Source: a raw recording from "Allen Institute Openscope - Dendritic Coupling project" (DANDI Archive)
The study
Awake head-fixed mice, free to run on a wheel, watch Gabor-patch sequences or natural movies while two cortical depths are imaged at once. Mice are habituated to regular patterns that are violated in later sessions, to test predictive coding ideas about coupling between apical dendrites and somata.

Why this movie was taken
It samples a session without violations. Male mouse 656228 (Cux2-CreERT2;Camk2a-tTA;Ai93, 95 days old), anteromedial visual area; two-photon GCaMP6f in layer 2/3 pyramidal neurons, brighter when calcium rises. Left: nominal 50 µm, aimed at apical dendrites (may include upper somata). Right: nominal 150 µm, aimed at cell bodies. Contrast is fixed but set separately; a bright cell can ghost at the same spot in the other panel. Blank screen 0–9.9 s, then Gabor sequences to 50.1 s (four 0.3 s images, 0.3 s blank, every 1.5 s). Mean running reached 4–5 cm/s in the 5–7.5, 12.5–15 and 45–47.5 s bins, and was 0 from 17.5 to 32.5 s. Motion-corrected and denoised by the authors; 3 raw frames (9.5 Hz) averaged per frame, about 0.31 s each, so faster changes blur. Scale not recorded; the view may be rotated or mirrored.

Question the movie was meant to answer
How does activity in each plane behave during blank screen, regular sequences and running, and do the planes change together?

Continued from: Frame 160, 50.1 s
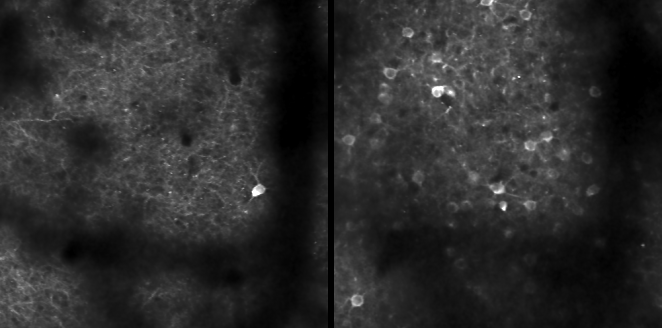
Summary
Layer 2/3 pyramidal neurons combine long-range input, largely on superficial dendrites, with basal input, and spike at the soma. GCaMP6f reports calcium entering through channels opened by spikes and, in dendrites, also by local events. Activity stayed sparse and often recurred in the same cells. One deep soma lit up in every running bout (about 4.7–7.3, 12.0–14.2, 33.4–35.6 and 43.8–49.2 s) and was otherwise dark. A group of long superficial dendrites fired in the blank screen (4.4 s) and again at 10.1, 11.7, 21.7, 24.0 and 33.1 s. While the mouse was still, puncta and short segments flickered (19.5–20.5 s) and deep somata rose briefly (19.9, 21.4, 25.8 s). A branching superficial tuft and several deep neurons rose together at 37.5–38.1 s, without running. Three other dendritic pieces were co-active twice (39.7, 42.9 s). During faster running the bright superficial cell, a soma beside the vessel shadow and a small soma rose together (45.7–46.3 s), then diverged as other cells fired (47.3–48.5 s). Both planes were quiet by 50.1 s.

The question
The movie answers partly. Blank screen and sequences: transients occurred in both planes without images (4.1–7.3 s), and overall activity was nearly the same in all five 0.3 s phases of the sequence. No structure was seen to respond reliably: the tuft active at 37.5–37.8 s was silent at the same phase at 39.1 s. Running: it was not required, but one deep soma's mean signal followed the 20 running bins closely (r = 0.94; at most 0.17 when the bins were rotated against each other). It was picked out after looking, and arousal or axial motion could contribute, although neighbouring cells held steady; two days later the same cell again rose mainly in running bins, with a clear rise at rest too. The vessel-shadow soma and the small soma joined running bouts at 14.2 and 46.3 s. Published work finds cells of both signs in this area (PMC8967903). Planes: active area rose and fell together, even when compared between non-overlapping parts of the field (r = 0.74; at most 0.46 when shifted in time), but most of this came from the two broad events at 37.5–38.5 and 45.7–48.5 s (0.12–0.25 without them). This suggests shared drive, not coupling between one soma and its own tuft, which remains untested.

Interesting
First, one deep soma behaved like a running or arousal signal in a field where most cells did not. I am fairly confident of the association here, less of its cause. Pupil and face video, finer running speed and a calcium-independent red reference would separate arousal, movement and axial motion.

Second, at 37.5–38.1 s fine deep processes lit up directly beneath the base of the active tuft, running in different directions from it, while a very dim deep soma kept the tuft's time course. Either could belong to the tuft's cell, and I cannot say which. The brighter stacked soma is a poor candidate, because it fired again at 48.2–48.9 s with the tuft silent. A z-stack through the gap between the planes would decide.

Third, a deep soma beside the vessel shadow and its long dendrites rose and faded together (45.7–47.6 s). Back-propagating spikes probably carried calcium well into the dendrites; I am fairly confident that it is one cell, less so of the direction of spread. Faster single-plane imaging, or patching the soma, could test this.

Fourth, the adjacent pair stayed much brighter than its neighbours with almost no change. The core of its brighter member is clipped in the display, so only its rim could be judged. High indicator expression, raised resting calcium or poor health could explain this, and I cannot rank them confidently. A calcium-independent red reference, lifetime imaging or later histology would separate them.

